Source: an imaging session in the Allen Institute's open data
# When the world slides forward, the mouse flinches and medial VIP cells respond

A mouse that walks forward sees the world stream from its nose towards its tail. The reverse, a scene sliding from back to front, is what one eye would see if the mouse were slipping backward or swinging towards that side. In this mouse, that reverse flow set off a small jerk of the body almost every time it appeared at full strength. It also excited half of the active VIP interneurons recorded in two medial visual areas, AM and PM. These cells hardly responded to ordinary front-to-back flow, the direction that VIP cells in primary visual cortex are known to favour in faint gratings.

The same recording held a second surprise. VIP cells are often treated as one population that rises and falls with arousal, and during running most did rise together. But a large patch of moving dots split about half of them into two opposed groups, one that responded to the patch alone and one that responded when the patch lay within a differently moving background.

## The cells and the experiment

VIP cells are inhibitory neurons named for the vasoactive intestinal peptide they make. Other work has shown that they mainly inhibit somatostatin interneurons, which in turn inhibit pyramidal cells and inhibit the VIP cells back. An active VIP cell is therefore thought to release nearby pyramidal cells from inhibition. What excites VIP cells tells us when a piece of cortex is likely to turn up its gain.

A 170-day-old female mouse, with the calcium indicator GCaMP6f in her VIP cells, sat head-fixed on a wheel. A two-photon microscope imaged four areas at once, 9.5 times a second, at two depths each between 140 and 266 µm. This account rests on 80 cell bodies with clear activity: 24 in primary visual cortex (V1), 10 in the anterolateral area (AL), 20 in the anteromedial area (AM) and 26 in the posteromedial area (PM). A similar number were too small or too quiet to use, and four probable duplicates between depths were set aside.

For 50 minutes the mouse watched 1,989 one-second displays of moving dots, half a second apart, with no recorded task. The dots filled the screen, formed a circular patch, or formed a patch within a background moving another way. Backgrounds moved front to back, back to front or upward; these names assume the institute's usual single screen, facing the right eye. Coherence, the share of dots moving together, varied, as did speed, density and patch size. The mouse ran for only 1% of this time. Twelve minutes of flickering sparse noise followed.

Responses are given in SD, the standard deviation of each cell's own signal over the session, as the change from just before a display. One SD was typically a 28% change in fluorescence. Small negative values may only be the previous response fading. A little screen light reached the detector. It confirmed the stimulus timing to within about 30 ms, and it was removed along with the glow of the surrounding tissue.

## Medial VIP cells prefer back-to-front flow

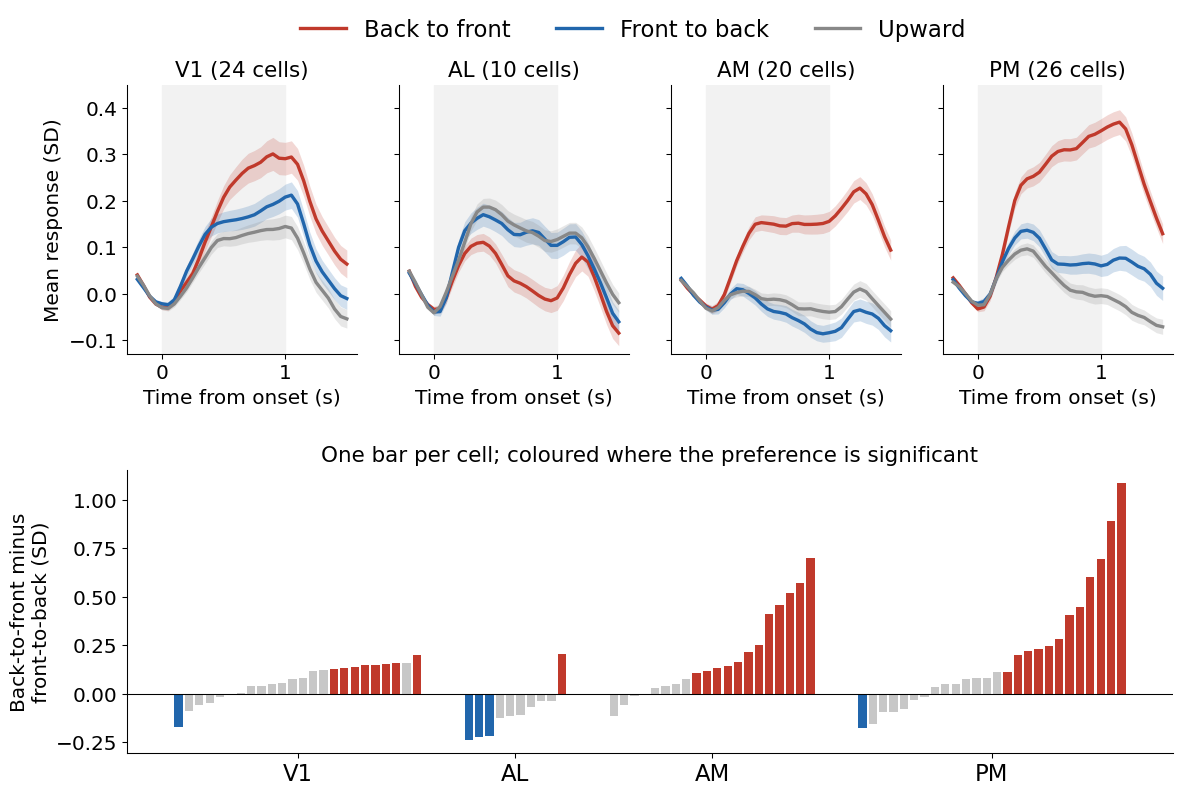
The upper panels show each area's average response to fully coherent flow, with or without a patch in it, and the display period is shaded. The lower panel shows each cell's preference. Twelve of 20 AM cells and 12 of 26 PM cells responded significantly more to back-to-front than to front-to-back flow. Just one of the 46 preferred the opposite. These 24, called flow cells below, rose by 0.36 SD for back-to-front flow, against −0.02 for front-to-back and 0.00 for upward flow. Uniform fields alone revealed the same preference in 19 medial cells and the opposite in none.

The preference was stable. Across all cells, preferences in the earlier and later trials correlated at 0.86, and shuffled direction labels almost never produced a selective cell. Counting the quiet cell bodies too, AM and PM held 28 cells with this preference and two with the reverse. From a single held-out trial, the AM and PM cells identified which of the two horizontal directions had been shown 83% of the time. The V1 cells managed 60%.

V1 and AL showed no clear preference for the flow itself. In the figure, eight V1 cells lean weakly towards back-to-front flow and three AL cells away from it, but these leanings appeared only when the field held a patch moving the opposite way. With uniform fields, the two directions differed by just 0.01 SD in V1 and 0.03 SD in AL, and only one V1 cell told them apart.

Earlier work found that nearly all V1 VIP cells prefer front-to-back motion of faint gratings (Millman and colleagues, 2020, PMC7591255). That bias evidently did not carry over to bright dots in this resting mouse. AM and PM, along with AL, are known to be among the areas most sensitive to coherent motion (Sit and Goard, 2020, PMC7366664). The simplest guess is that medial VIP cells pool local excitatory cells tuned to wide-field flow. But the mouse's behaviour complicates that reading.

## The same flow triggers a flinch, and the cells carry both

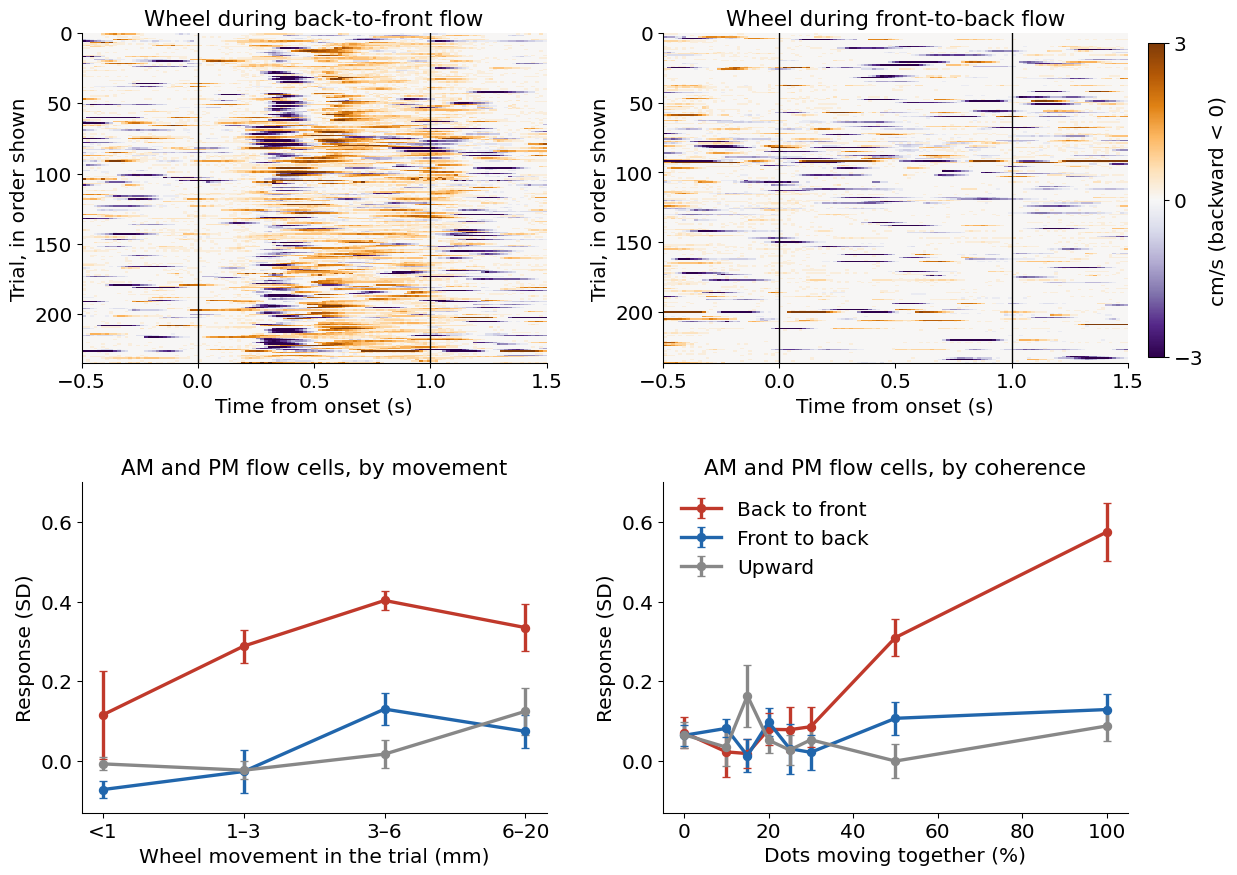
In the upper panels each row is one trial of wheel movement. On trials that began with the wheel at rest, back-to-front flow moved it by more than a millimetre in 103 of 108 cases, or 95%. Front-to-back flow was accompanied by such movement on 40% of trials and upward flow on 35%, at scattered times. The flinch was stereotyped. It began a median 0.30 s after the dots appeared, covered about 4.6 mm, and in two thirds of cases went backward first. It did not habituate, appearing on 31 of 32 such trials in the last block of dots. It looks like a postural correction to an apparent slip or turn, although the wheel alone cannot establish that.

VIP cells respond to movement, so the flow cells might simply report the flinch. In part they probably do. Twenty-one of the 24 also responded to twitches that occurred without back-to-front flow. Those twitches raised them by 0.18 SD, whereas the flow-triggered flinch, measured in the same way, came with a rise of 0.44 SD. An ordinary twitch thus reproduces about 40% of the response.

The rest is hard to explain by the amount of movement. Among trials with 3 to 6 mm of wheel travel, the cells gave 0.40 SD for back-to-front flow, 0.13 for front-to-back and 0.02 for upward flow (lower left). Across back-to-front trials, their response had no overall correlation with the size of the flinch. Allowing for the size of wheel, eye and pupil movements together reduced their preference from 0.39 to about 0.3 SD. Shaking of the brain is an unlikely cause, since bright inactive specks in the same planes did not change on average. The surrounding tissue changed only about a tenth as much as the cell bodies.

Two observations keep the question open. On the seven back-to-front trials with almost no wheel movement, the response was small and uncertain, 0.12 ± 0.11 SD. And timing cannot separate the two: cells and wheel both began to distinguish the directions between 0.2 and 0.25 s. The likeliest account is that visual and movement-related inputs converge on these cells. A motor signal peculiar to this reflex, and poorly captured by the wheel, remains possible.

## The flow cells need strong coherence, while V1 cells need only dots

The lower right panel shows flow cells chosen from other trials and then tested with noisy motion, in the opening block, when their responses ran higher than later. Up to 30% coherence, back-to-front flow moved them by no more than 0.09 SD, about as much as the other directions did. At 50% they reached 0.31 SD, and at full coherence 0.58 SD. The flinch also grew with coherence, but it was about 2 mm at both 30% and 50%, so it does not explain the first step.

The eyes were more sensitive. Their drift reversed with the direction of the dots, as expected of the gaze-stabilising optokinetic reflex. At 20 to 30% coherence, eye drift separated the two horizontal directions with a score of 0.86, where 0.5 is chance and 1 is perfect. The best-weighted combination of AM and PM cells scored 0.64. The eyes scored 0.69 even at nominally zero coherence, so their exact threshold is uncertain. They also distinguished full-strength flow within about 0.15 s of onset, a little before the cells did.

Calcium in a few dozen cells is a slow and noisy measure, but these VIP cells seem unlikely to carry the signal that steers the eyes. This fits anatomy from other work: cortical neurons that project to the brainstem's optokinetic nuclei favour back-to-front motion but are sparse in AM and PM (Liu and colleagues, 2023, PMC10733370). The flow cells behave more like detectors of unmistakable wide-field motion, as a high threshold on pooled input would produce.

The other areas treated coherence differently. Averaged over directions, V1 cells responded equally to random and fully coherent dots, 0.23 SD for each. AL cells preferred disorder, falling from 0.26 SD for random dots to 0.07 SD for coherent ones.

## One group responds to a lone patch and is silenced by its surround

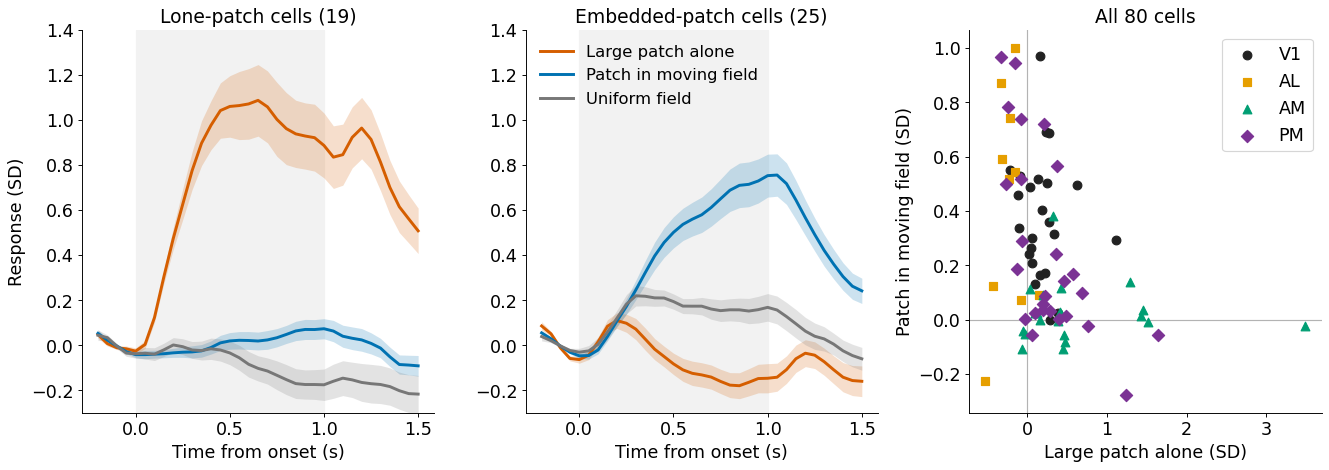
The strongest average visual responses came from the largest patch, which covered about a third of the screen, judging by the light it gave off. Nineteen cells responded significantly more to this patch alone than to the same patch within a front-to-back or upward background. Nine lay in AM, eight in PM and two in V1. On held-out trials they rose by 0.98 SD for the lone patch and by 0.03 SD when the background was added (left panel). The surround removed essentially the whole response.

These lone-patch cells responded to either direction of the patch, and the wheel moved about equally in the two conditions, a median of 1.2 and 0.9 mm. The three smaller patches gave 0.11 SD or less. Those patches may simply have missed the cells' receptive fields, which were not mapped here.

Twelve of the 19 were also flow cells. So the weak response of medial VIP cells to front-to-back flow does not mean that they cannot see that direction. Lone-patch cells gave 0.85 SD to a lone patch moving front to back, and lost the response when the motion filled the screen.

In V1, VIP cells are known to prefer small stimuli, while somatostatin cells prefer large ones (Dipoppa and colleagues, 2018, PMC5946730). Inhibition from somatostatin cells recruited by the surround is thus a plausible mechanism, though it would have to act over a very large spatial scale. One guess follows: the preference for back-to-front flow may arise partly because that direction escapes some of the suppression. The lone patch also left the screen darker, but dimness alone is not enough: sparse dots moving front to back or upward over the whole screen were dimmer still and gave −0.01 SD.

## A second group responds to a patch within a moving background

Twenty-five other cells did the reverse (middle panel). Nine lay in V1, seven in AL and nine in PM, and none in AM. On held-out trials they gave −0.10 SD to the lone patch, 0.18 SD to a uniform moving field and 0.56 SD to the patch within a field moving another way. The combination drove them about three times as strongly as the uniform field, even on trials when the wheel stayed still, although the patch by itself gave only a brief blip. Only one of them was a flow cell.

This extra response came late. For the first 0.3 s the cells responded alike to uniform and patched fields, and the two separated at about 0.4 s. Such a delay suggests that the motion boundary is signalled through recurrent or feedback connections. If these cells disinhibit their neighbours, they could help a moving object stand out from its background.

Across all 80 cells, responses to the lone and embedded patch were negatively related, with a rank correlation of −0.46, and hardly any cell responded strongly to both (right panel). Much of this is a difference between the imaged sites, since the relation was absent within V1, AL and AM. It was strong within PM, where a single plane held six cells of the first kind and eight of the second. The split could reflect two VIP subtypes. It could also reflect one kind of cell whose receptive field falls differently on the patch's edge.

These cells were not general detectors of conflicting motion. The two smallest patches added little or nothing. A large patch moving against a back-to-front background gave only 0.22 SD, although its mirror image gave 0.68 SD. Both patch findings also rest on few trials, 25 with the lone patch and 38 with the embedded one.

## V1's VIP cells are the slowest to rise

Visual signals generally reach V1 before the higher areas, but the VIP cells did not follow that order. Among cells excited by screen-filling dots, the median time to half of the peak was 0.20 s in PM, 0.25 s in AL, 0.26 s in AM and 0.33 s in V1, the AM figure resting on back-to-front flow. Over all such displays, the PM and AL averages peaked within about half a second and then sagged, whereas the V1 average kept climbing until the dots vanished. At that point all 24 V1 cells declined, while eight of the 20 AM cells gave a further brief rise.

Speed also depended on the display. Within PM, lone-patch cells reached half of their peak in about 0.2 s and embedded-patch cells in 0.43 s, each to its preferred display. Yet the same embedded-patch cells took only 0.18 s for screen-filling dots in general, so they are not simply slow cells. Calcium signals lag spikes, and a response that keeps growing reaches its halfway point later, so these figures describe build-up and not first spikes. They suggest that one VIP cell can receive both prompt sensory drive and slowly accumulating network input, with the slow part weighing most in V1.

## Running recruits most cells, and twitches favour the flow cells

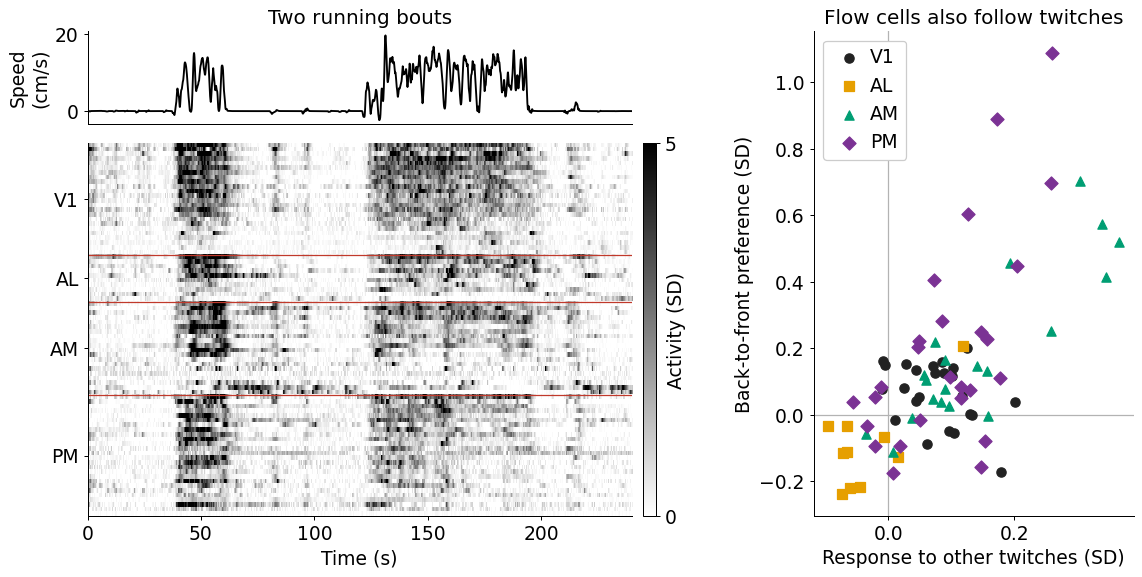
Against all this selectivity, running was a large and widely shared influence. The mouse made three long runs during the closing noise stimulus, two of which are shown on the left. Fifty-two of the 80 cells rose by more than half an SD in every run. The median rise was 1.1 SD, three times the flow cells' response to their preferred direction. Three cells, two in AM and one in AL, did the opposite. They were below their resting level in every run, and two of them fell almost silent during the longer runs.

During the dots, wheel movement and pupil size predicted a median 14% of a cell's held-out fluctuations, and the timing and broad type of display predicted 3%. Most of that gap came from the few brief runs. While the mouse sat, behaviour predicted about 6% and the display 3 to 4%.

Almost no active cell was indifferent to the displays: 78 of 80 showed some time-locked change, though part of that may come through evoked movement. Yet large single events were sparse. At rest, the median cell produced about three clear calcium transients a minute, each a little under a second wide at half height. The median flow cell produced one on only 14% of back-to-front trials, against 5% of front-to-back trials, and the most dependable cell did so on 57%. The mouse's flinch was far more reliable than a large event in any one of these cells.

Brief and sustained movement also weighted the cells differently. Twitches excited nearly two thirds of the cells, including most of those in V1, but raised the flow cells about three times as much as the rest. A cell's response to twitches at other times predicted its preference for back-to-front flow, with a rank correlation of 0.56 (right panel). Its response to running predicted neither that preference (0.16) nor its twitch response (0.12). This suggests two routes into the VIP population. One, plausibly the cholinergic drive long linked to locomotion, lifts most cells during running. The other acts most strongly on particular medial cells when the body or the scene suddenly shifts.

## What this mouse suggests

The session shows that VIP cells a short distance apart can share a response to running and still respond to opposite visual situations. It is one mouse, with one site per area, so differences between areas could partly be differences in the part of the visual field each site viewed. Neither somatostatin nor pyramidal cells were recorded, and their roles are inferred from other work.

The guess worth testing is that medial VIP cells open a brief window of disinhibition when vision or the body signals an unplanned displacement. Flow that fails to provoke a flinch, and the same flinch provoked in darkness, would tell how much of that signal is seen and how much is felt or commanded.

